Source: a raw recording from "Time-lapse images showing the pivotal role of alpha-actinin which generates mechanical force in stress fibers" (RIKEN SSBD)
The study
The authors reduce the actin crosslinker alpha-actinin in mouse C2C12 myoblasts with an shRNA against all four isoforms (a knockdown, not a knockout) and compare them with cells expressing a non-targeting shRNA. The dataset holds confocal movies of stress fibers, FRAP of GFP-actin, and migration movies on glass or soft gel.

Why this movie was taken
It is one of several recordings in a single-cell migration assay, collected to compare knockdown and control cells on stiff and soft surfaces. Here knockdown cells were seeded sparsely on a fibronectin-coated 2.3 kPa polyacrylamide gel and grown overnight. Grey is phase contrast, with no fluorescence; 37 C, 5% CO2. There are 25 frames, 10 min apart, from 0 to 240 min; no stimulus or drug is recorded. Field 353 x 265 µm, 0.441 µm per pixel. One of 7 focal planes (2 µm apart) is shown throughout, with fixed contrast and no drift or background correction. Bright halos can clip. Whole-field brightness changes are probably instrumental, and stationary blurred rings probably out-of-focus material or optics (both inferred).

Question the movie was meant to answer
How do alpha-actinin knockdown cells move and change shape on a soft gel over 4 hours?

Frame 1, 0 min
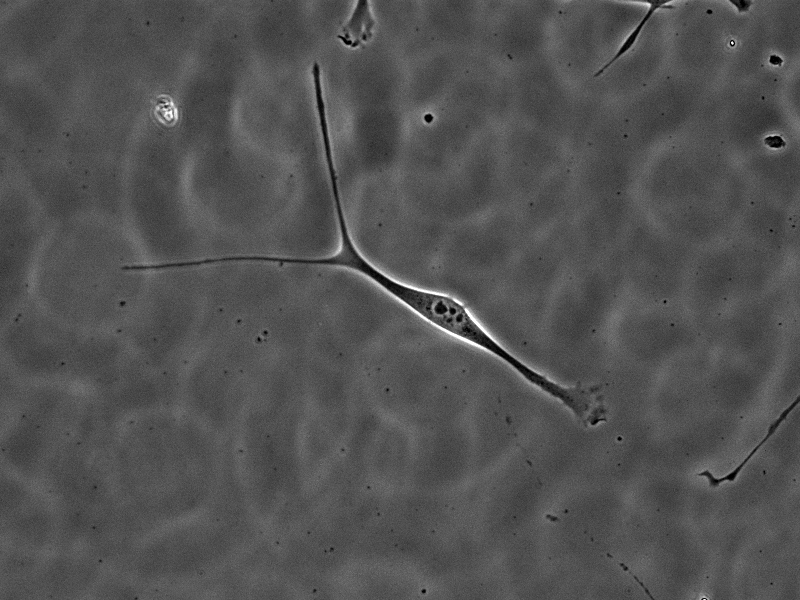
A C2C12 myoblast crawls by polymerising actin to push out a thin lamella, gripping fibronectin through integrin adhesions, and using myosin II to pull the body forward and free the rear. Alpha-actinin normally crosslinks actin filaments, helping bundle stress fibers and couple them to adhesions, so its knockdown probably alters how contractile force is organised and passed to the substrate. Weaker pull cannot be assumed: in lung fibroblasts, depleting one isoform, alpha-actinin-4, raised traction force [PMC2978680]. A 2.3 kPa gel yields under traction, and in many adherent cells such softness already limits spreading and adhesion growth. The movie asks whether these cells can still polarise, advance and release their tails.

The central cell is attached but poorly spread, drawn into a spindle whose bright phase halo marks a thick body around a nucleus with several dark nucleoli. One end opens into a small, ragged fan with dark folds at its margin, probably a ruffling lamella and the likely front. At the opposite end the cell forks into two slender arms, roughly 85 and 95 µm long and lacking a broad fan; their straightness suggests that they are anchored and under tension. They could be unreleased tails or older protrusions, which one frame cannot decide. Long, thin tails also trail from control cells on the same gel, so this shape cannot be credited to the knockdown.

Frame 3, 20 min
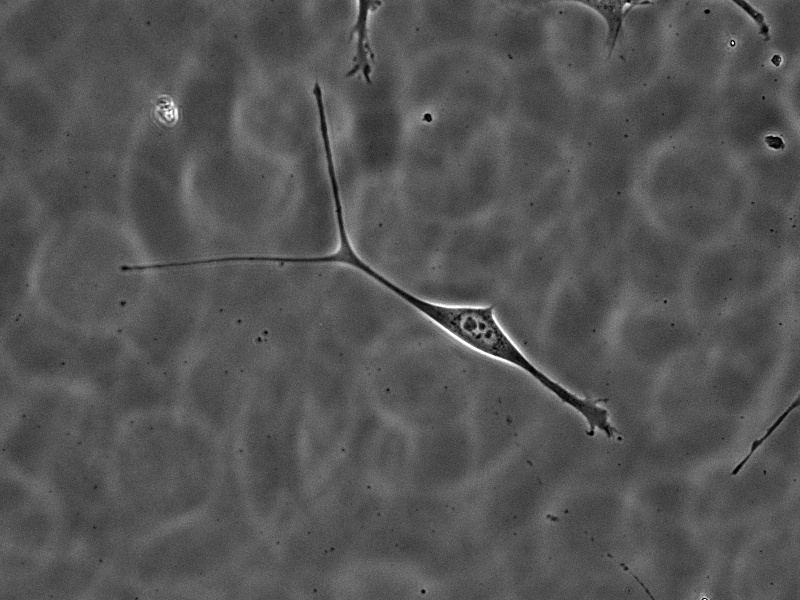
The central myoblast is translocating its body toward the ragged fan, supporting that end as the front: the nucleus has advanced about 17 µm in 20 min, while the fork has barely moved. The process between body and fork has therefore lengthened and thinned, as expected if the cell's contents are pulled forward while its rear stays anchored. Residual actomyosin contractility probably supplies that pull. The leading margin advances less, roughly 10 µm, and its fan narrows into short, dark spikes, so protrusion continues without a broad lamella.

The rear arms behave differently. One steadily withdraws its tip by about 10 µm yet stays straight, consistent with tension and gradual adhesion release; the other tip holds. This favours trailing tails over active protrusions. By 20 min the body also draws out a sharp side corner, perhaps a new protrusion or an attachment point.

Among the neighbours, one process extends about 15 µm and another loses its hooked tip and retracts, so these knockdown cells can both protrude and release.

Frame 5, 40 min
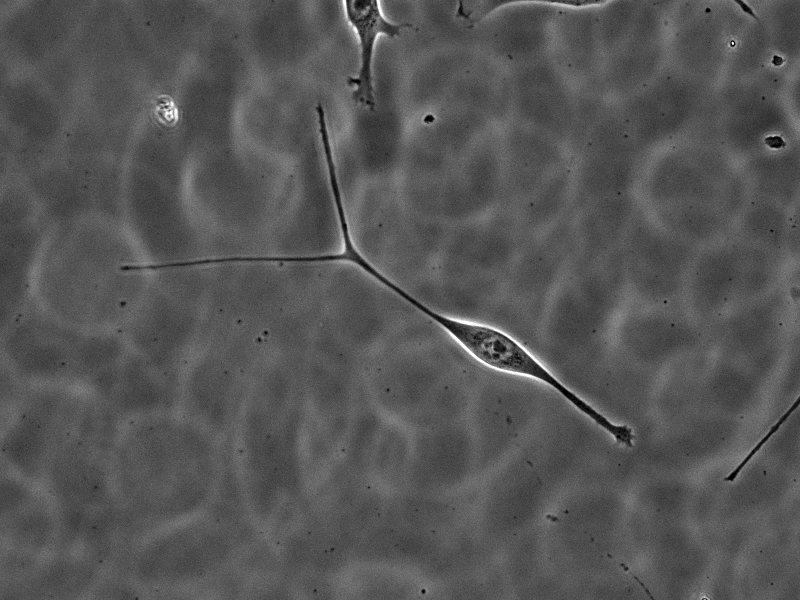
The central myoblast keeps pulling its body toward the front: the nucleus advances about 12 µm and the leading tip about 8 µm, somewhat slower than before. One rear arm shortens by a further 10 µm while the other tip stays put and the fork shifts only slightly, so incomplete tail release may be helping to hold the cell back.

The side corner blunts by 30 min and is gone by 40 min. A released attachment or a small protrusion that failed to stick would look the same here. Without that corner, the cortex probably pulled the body into a smooth, thicker spindle, consistent with its continuous bright halo. The front loses its side projections and shrinks to a small spiky knob, yet still advances, so a broad lamella is not needed here.

The neighbour near the shortening arm advances by about 12 µm, bringing its body into view and extending a side branch. Another neighbour's process broadens at 30 min but is slender again by 40 min, suggesting that wide protrusions can form without persisting.

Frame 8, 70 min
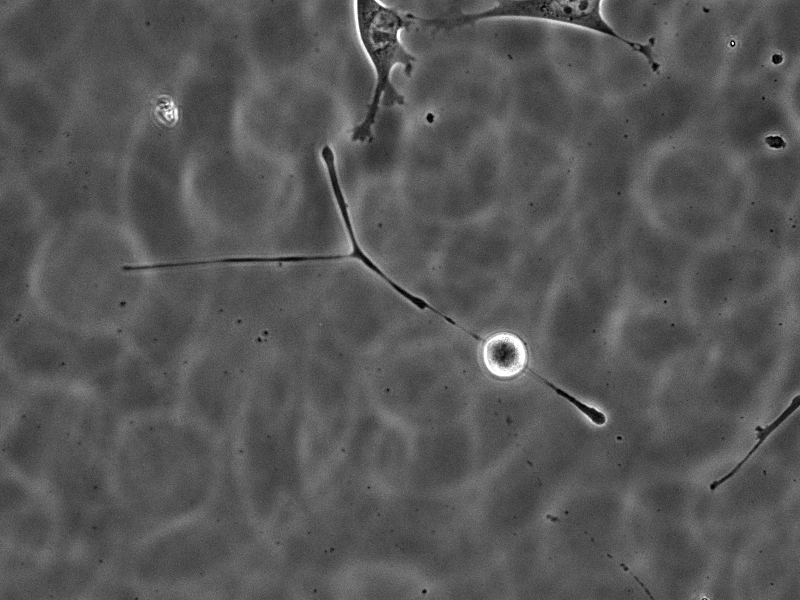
The central myoblast has stopped crawling and rounded up, probably to enter mitosis. At 50 min it is still a spindle, but its nucleoli are less distinct. By 60 min the body is contracting and its nucleus is no longer resolved, and by 70 min it is a smooth sphere about 20 µm across. In other dividing cells, focal adhesions disassemble while RhoA-driven myosin II tenses the cortex and osmotic pressure rises [PMC7423972]. If so here, alpha-actinin depletion has not prevented rounding. Detachment or early death remains possible, though no blebbing is visible.

The front keeps its spiky knob at 50 min, loses it by 60 min and withdraws about 16 µm by 70 min, so it probably lost its grip only as the body began to round. The shortening rear arm retracts another 18 µm, more than half of it after 60 min. Both end in bulbs and stay tied to the sphere by thin, beaded threads, so some cytoplasm is left stranded in the old processes; the other rear tip still holds.

Neighbours keep migrating, and the processes of two now meet, so the arrest is specific to this cell.

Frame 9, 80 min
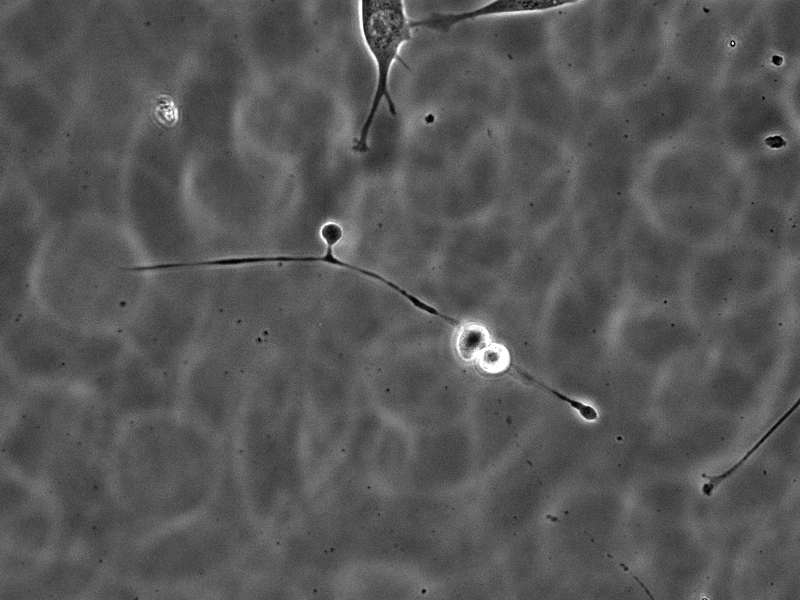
The central myoblast has divided: two daughters about 15-18 µm across now press together with a sharp cleft between them, confirming that the rounding was mitotic and ruling against early death. An actomyosin ring must have furrowed the sphere within these 10 min, so whatever alpha-actinin remains is enough for cleavage here; phase contrast cannot show whether abscission is complete. The daughters lie along the line of the tethers, as in other cells where retraction fibers orient the spindle.

The free rear arm collapses abruptly, its tip recoiling about 35 µm into a round bulb on a short stalk, which suggests that its last adhesions failed. The fork then slides about 12 µm toward the still-anchored arm, and the dividing pair shifts a similar distance that way, probably pulled by its tension. The front bulb withdraws another 6 µm.

One neighbour retracts its free tip out of view, while another narrows its side projection into thin branches.

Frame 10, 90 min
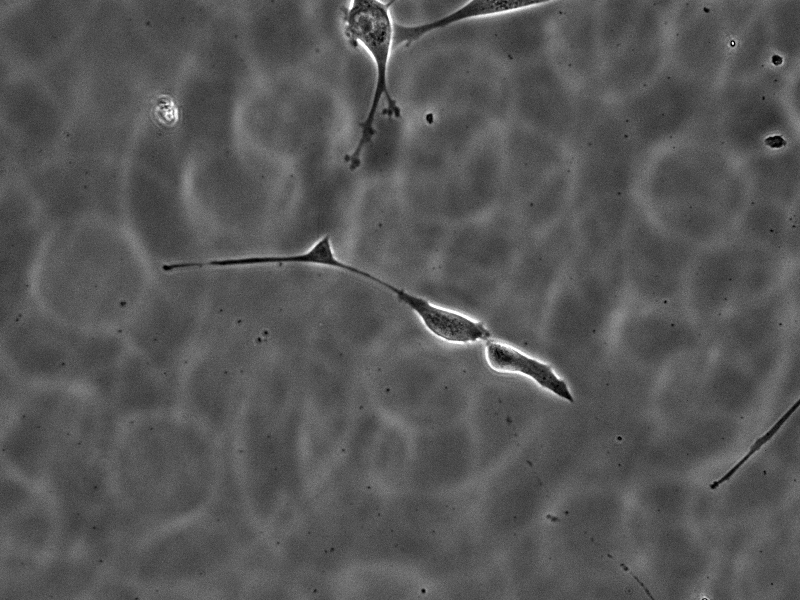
The two daughters are leaving mitosis and respreading, each along the process it inherited from the mother. Within 10 min the tight spheres have become tapered, granular cells about 45 µm long, with thinner halos as they flatten. In other cells, integrin-bearing retraction fibers guide this recovery as cortical tension falls and adhesions re-form, so alpha-actinin depletion does not prevent rapid respreading here. The daughters point away from each other and meet only at a narrow junction, probably a midbody bridge, though abscission remains unresolved.

The front daughter has absorbed its bulb into a broad, pointed extension whose tip lies about 12 µm further back, so cytoplasm is refilling the old process. The collapsed rear bulb has flattened into a triangle with a sharp apex, suggesting renewed attachment. The long-anchored rear arm now releases, its tip retracting about 18 µm, yet the fork stays put, perhaps held by that attachment.

The upper neighbour extends its ruffled tip by about 10 µm.

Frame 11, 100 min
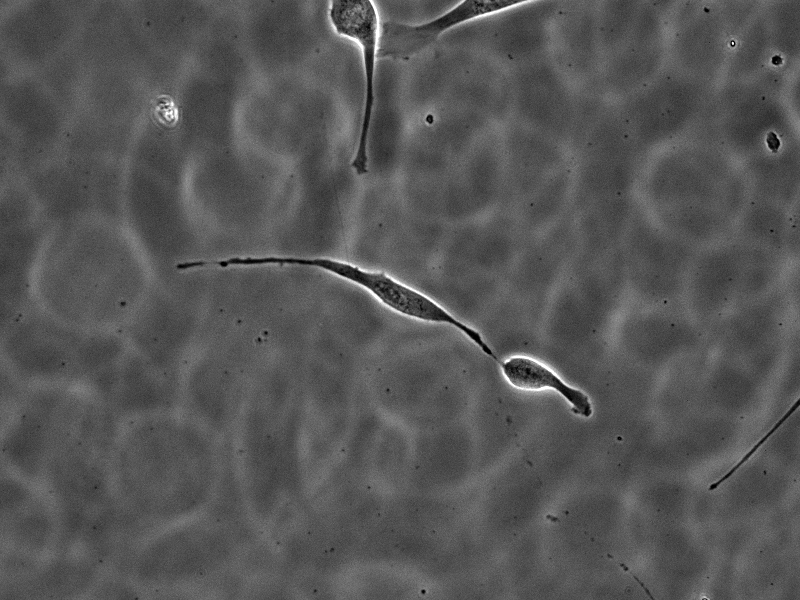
The daughters are migrating apart along the mother's old axis, turning division into two oppositely polarised cells. The rear daughter's body moves about 24 µm into its inherited process and the front daughter's about 13 µm the other way. Only a tapered tail and fine thread still link them, probably a stretched midbody bridge; tension from both cells may help sever it, but abscission is not shown.

The rear daughter respreads faster: its halo thins and dark nucleoli reappear, suggesting interphase nuclear organisation is returning. It absorbs the triangular bulb, so any renewed attachment there was short-lived, leaving a hair-thin strand, possibly a retraction fiber. Its far tip withdraws only about 6 µm, so that end still partly holds. The front daughter stays thicker but advances its tip about 9 µm, exchanging a sharp point for a small ruffled knob.

The upper neighbour loses its ruffled side branch, while the cell beside it unfurls a broad, thin lamella against it. Sheet-like protrusion therefore remains possible in this knockdown population, even on soft gel.

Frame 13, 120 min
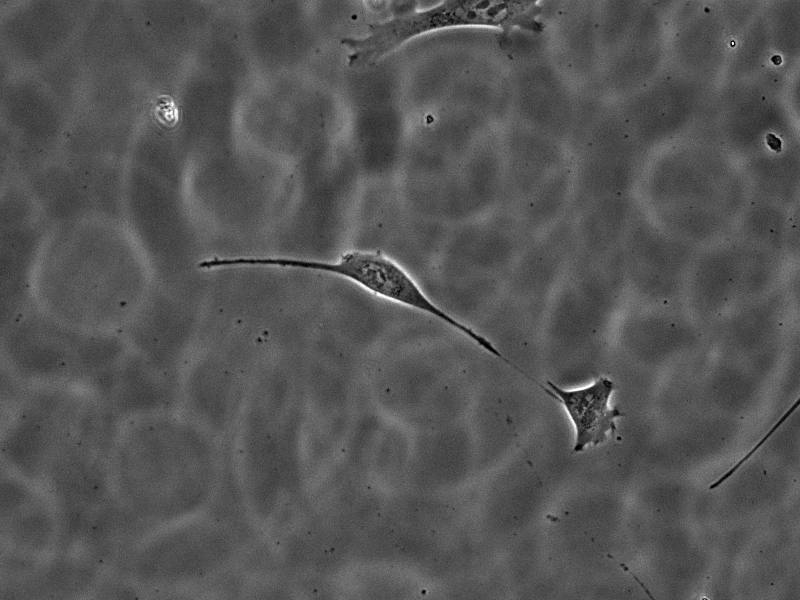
The front daughter now completes its respreading and becomes the faster-moving cell. By 110 min its body has filled the narrow leading process and advanced about 25 µm. By 120 min it has moved roughly 12 µm more and flattened into a polygon with a spiky front. Its concave sides suggest cortical tension between adhesive corners, so these knockdown cells can still spread and probably pull on this soft gel.

The rear daughter's body moves only about 13 µm away, mostly after 110 min, while small ruffles open on its side and its far tip withdraws about 12 µm. Its near tail barely shifts, so the thread between the sisters lengthens from about 6 to over 30 µm. Separation is therefore driven mainly by the front daughter, with abscission still unproven.

The upper neighbour withdraws its roughly 55 µm process within 10 min and becomes bright and round at the field edge, possibly entering mitosis; its lost side branch, thickened body and blurred nucleoli at 100 min may have been early signs. The cell beside it advances, with ruffled ends and a smoothly concave, probably tense edge.

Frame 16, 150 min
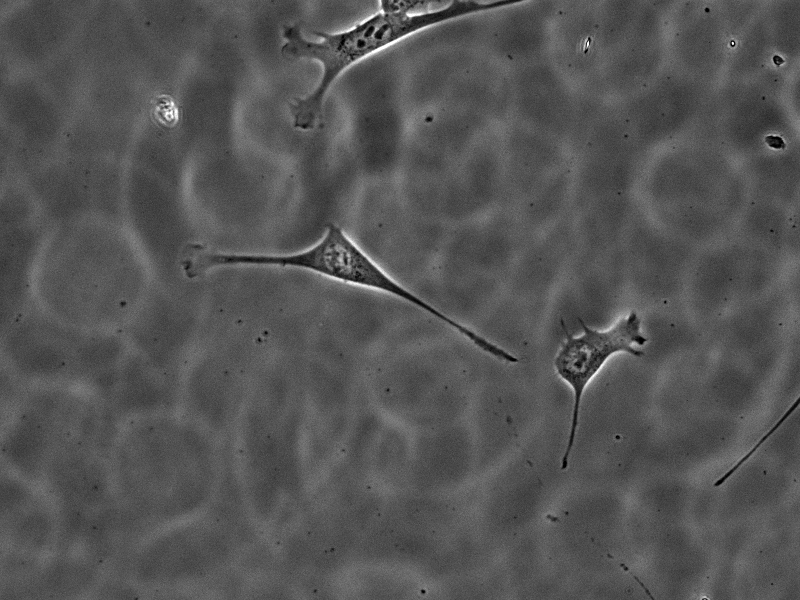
The sister daughters finally separate. The linking thread persists through 140 min, by then short and thick, and is gone by 150 min, leaving a gap of roughly 18 µm. This could be completed abscission or rupture of an already sealed remnant. The rear daughter's near tail ends close to where a small swelling, possibly the midbody, sat on the thread at 130-140 min, so the thread probably parted on the front daughter's side of it. That end lies about 9 µm further out than the tail did at 120 min, so adhesion probably holds it.

The front daughter has repolarised across the division axis. Its nucleus moves about 26 µm sideways and a ruffled lobe forms ahead. The opposite corner pushes about 10 µm outward, then holds while it is drawn into a thin tail about 35 µm long. The rear daughter's nucleus advances about 16 µm. Its far process, a trailing tail in the mother, stops withdrawing and opens a small ruffling fan by 150 min, so inherited tails can become fronts.

The upper migrating neighbour moves fastest, with its nucleus travelling about 50 µm behind two diverging ruffled lobes. Alpha-actinin depletion therefore permits rapid, though branched, migration here. The rounded neighbour is still round at 130 min; a granular cell appears beside the migrant by 150 min, possibly one of its daughters, but any division lies outside the field.

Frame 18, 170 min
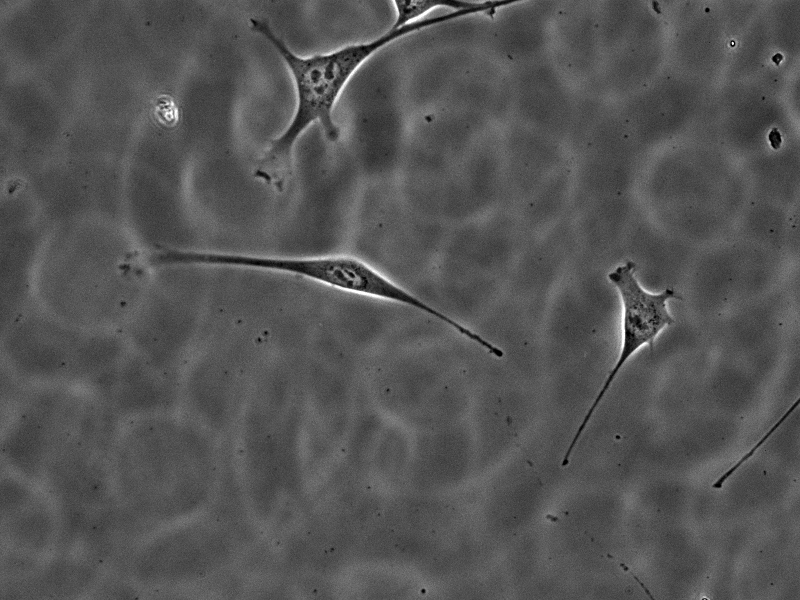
The sister daughters now show two ways that protrusion and body movement combine. The front daughter moves as a whole: its nucleus advances roughly 30 µm while the tail tip stays fixed, stretching the tail to about 50 µm. Its single front is remodelled into two ruffled corners, and the slender side spikes are gone by 160 min, so polarity is still being reset.

The rear daughter elongates instead. Its fan advances about 27 µm, but its nucleus shifts only about 7 µm, mostly sideways as the side corner retracts and the body becomes a spindle. The near tail withdraws about 8 µm by 160 min, ends in a small knob and then holds. Protrusion is outpacing body transport, probably because weak pull or residual rear adhesion limits it.

The upper neighbour shifts its weight to one lobe: that lobe advances about 30 µm and the nucleus follows by a similar distance, while the competing lobe narrows to a spike. By 170 min a short new branch already sprouts beside the leading lobe, so the choice of front is not exclusive. Its concave edges suggest continuing contractile tension despite knockdown.

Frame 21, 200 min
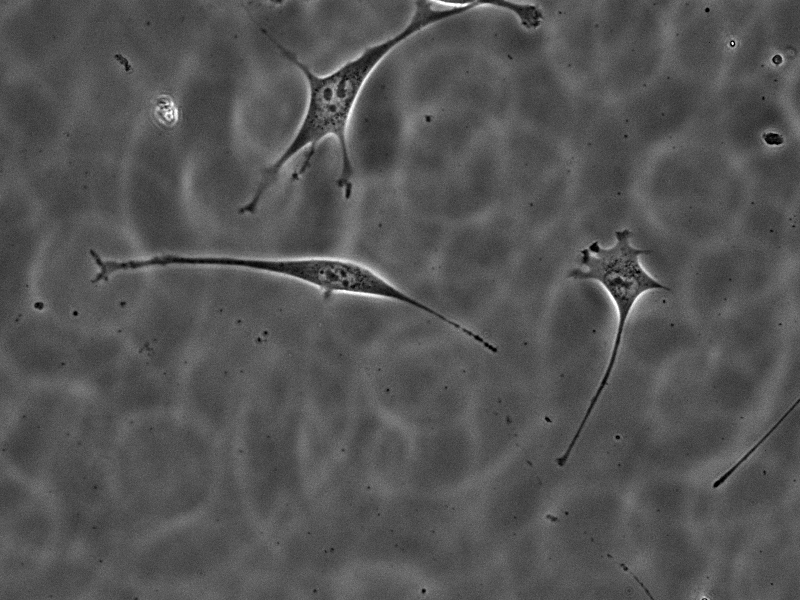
Alpha-actinin knockdown cells keep protruding here, but multiple competing fronts increasingly replace directed travel. The front daughter's nucleus advances about 18 µm, mostly by 190 min, slower than before. Its leading end first forms one wide ruffled edge, then splits by 200 min into several short points joined by concave arcs. Actin assembly probably persists at adhesive corners while cortical tension pulls in the edge between them. Its tail tip stays fixed, stretching the tail to about 70 µm, so failed rear release may add drag.

The rear daughter's fan narrows to a knob, advances about 12 µm and forks, yet its nucleus moves only about 4 µm. Its held tail becomes more beaded, suggesting thinning cytoplasm without release.

The upper neighbour now splits its effort between two leading branches: the new branch beside the main lobe lengthens by nearly 30 µm overall, after a partial retraction at 190 min. The lobe that lost out earlier thins to a thread, while the nucleus shifts only about 9 µm. Control cells on the same gel also run several points joined by concave arcs, so branching is not peculiar to the knockdown.

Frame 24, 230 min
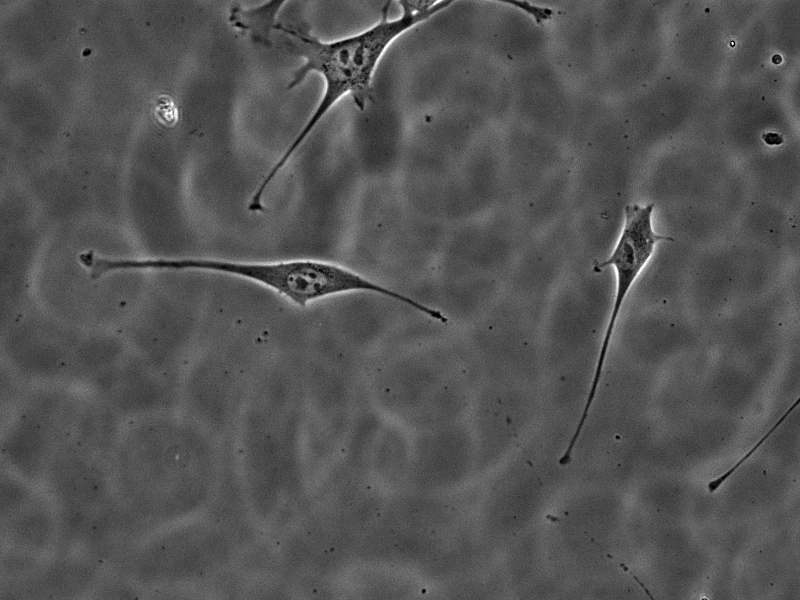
The rear daughter's body is already advancing before its held tail lets go, so pull on the body probably loads the tail until its last strong adhesions fail. The nucleus advances about 13 µm in nearly equal steps of 4-5 µm from 200 min on. The near tail barely moves until 210 min, withdraws about 4 µm by 220 min, then slips about 19 µm by 230 min into a thicker, less beaded process. The front gains only about 4 µm, trading its fork for a small ruffled fan, so this interval goes mainly into moving the body.

The front daughter keeps its tail tip fixed, but withdraws several competing corners and narrows around one ruffled front. Nucleus and front each advance about 12 µm, so polarity partly recovers despite rear drag.

The upper neighbour draws its body back from its leading branches: one disappears by 210 min, and the nucleus retreats about 19 µm by 220 min. The other branch thins while its tip gains about 7 µm, then loses about 12 µm by 230 min, behaving more like a tail. New ruffles open on the opposite side, where a lamella of uncertain ownership enters. Fronts and tails thus interchange within tens of minutes in these knockdown cells.

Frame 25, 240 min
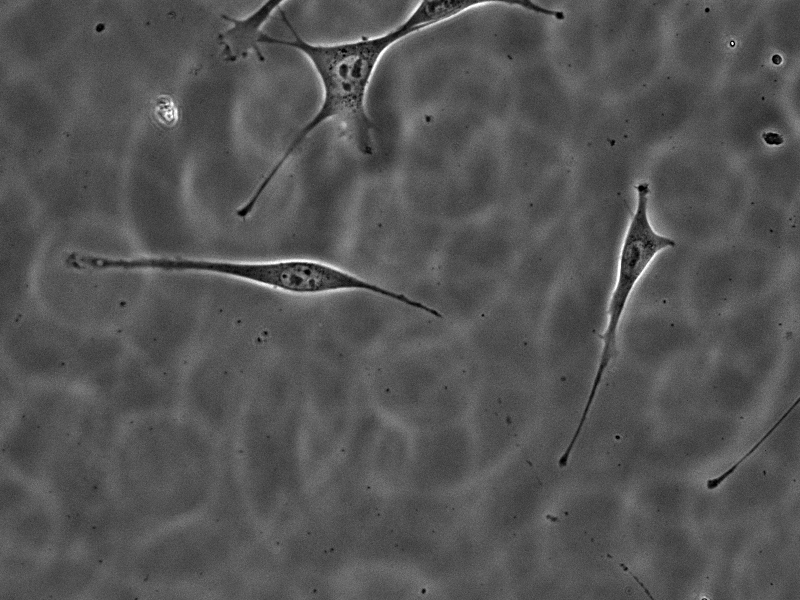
The knockdown cells finish the movie still reworking several fronts, with protrusion outrunning body transport. The rear daughter's front gains about 7 µm while its fan collapses into a narrow, ruffled tip. Its nucleus moves only about 3 µm and its tail about 3 µm, so the large slip of the previous 10 min does not continue and the tail has probably gripped again. Its side corner retracts into a smooth spindle, as expected if the cortex stays tense.

The front daughter extends its tip about 9 µm, withdraws one side corner and widens the opposite spike into a concave-edged corner. Its nucleus hardly moves and its tail tip remains fixed, while a small ruffle and thicker cytoplasm appear along the tail.

The upper neighbour opens a thin lamella that reaches about 20 µm further, and its nucleus follows by about 6 µm. Its thinned branch also re-extends by about 7 µm, so the cell is again protruding on the side its body had been leaving. This restless switching of fronts also occurs in control cells on the same gel, so the knockdown's contribution cannot be read from this field.

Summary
The mother myoblast begins as a polarised crawler: a small ruffling front advances while two long rear arms release unevenly. Its nucleus moves about 29 µm by 40 min. It rounds by 70 min, divides by 80 min and respreads from 90 min, with the daughters growing along processes left by the mother. A thread links them until it disappears by 150 min. The front daughter then turns off the division axis and drags a tail whose tip stays fixed to 240 min. The rear daughter moves back along the mother's former tail, which opens a ruffling fan by 150 min. Its body advances from 200 min, and its opposite tail slips only afterwards, at 230 min, and then holds.

Neighbours also migrate, branch and change fronts. The working cycle is probably actin-driven protrusion, adhesion at a few corners, actomyosin pull on the body and stepwise rear release. Phase contrast shows the resulting shapes and movements, but not the actin, adhesions or forces themselves.

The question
The movie answers this partly. On this soft gel, knockdown cells move in bursts and are mostly spindle-shaped or branched, with small ruffled fronts, concave edges and long tails. They can translocate (0-40 min; upper neighbour, 120-150 min), divide and respread (70-120 min), form a broad lamella (100 min) and switch fronts (150-240 min). Protrusion often outruns the nucleus, and some tails remain anchored for over an hour (150-240 min). Mitosis interrupts the central cell's track, few cells are followed and neighbours are cropped.

Two control movies on the same gel show the same repertoire: branched fronts with concave edges, tails of 100 µm or more held for over an hour, and daughters that respread into a retained process and part roughly 50-80 min after furrowing, against about 70 min here. None of these behaviours is therefore peculiar to alpha-actinin loss. Any effect must lie in rates or frequencies, which need many cells, and glass recordings are needed to judge softness.

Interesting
1. The mother keeps cytoplasm-filled processes through rounding, and each daughter respreads into one (70-100 min). Retraction fibers are known to guide respreading elsewhere [PMC7614879], and control cells do much the same here. Inherited processes may set early polarity, although the front daughter later turns away. The association is clear, but causation is uncertain. Laser-cut one process at metaphase and follow daughter direction.

2. A trailing arm becomes a leading process: its tip retracts until about 120 min, then re-extends past its 0-min position by 240 min. Old adhesions or deposited matrix may offer a reusable track. The conversion is certain; the track is a guess. Image paxillin and labelled fibronectin, and test unvisited gel.

3. Tails hold, then slip: the rear daughter's shortens about 19 µm by 230 min, after its nucleus has begun to advance, while the front daughter's tip stays fixed. One control tail never lets go: it breaks and leaves a long fragment behind. Release may be limited by weak pull or persistent adhesion, and weak pull is not assured, since alpha-actinin-4 depletion raised traction in fibroblasts [PMC2978680]. Holding and slipping are well supported, the mechanism is not. Combine traction microscopy with adhesion imaging, in controls and shRNA-resistant alpha-actinin rescue.

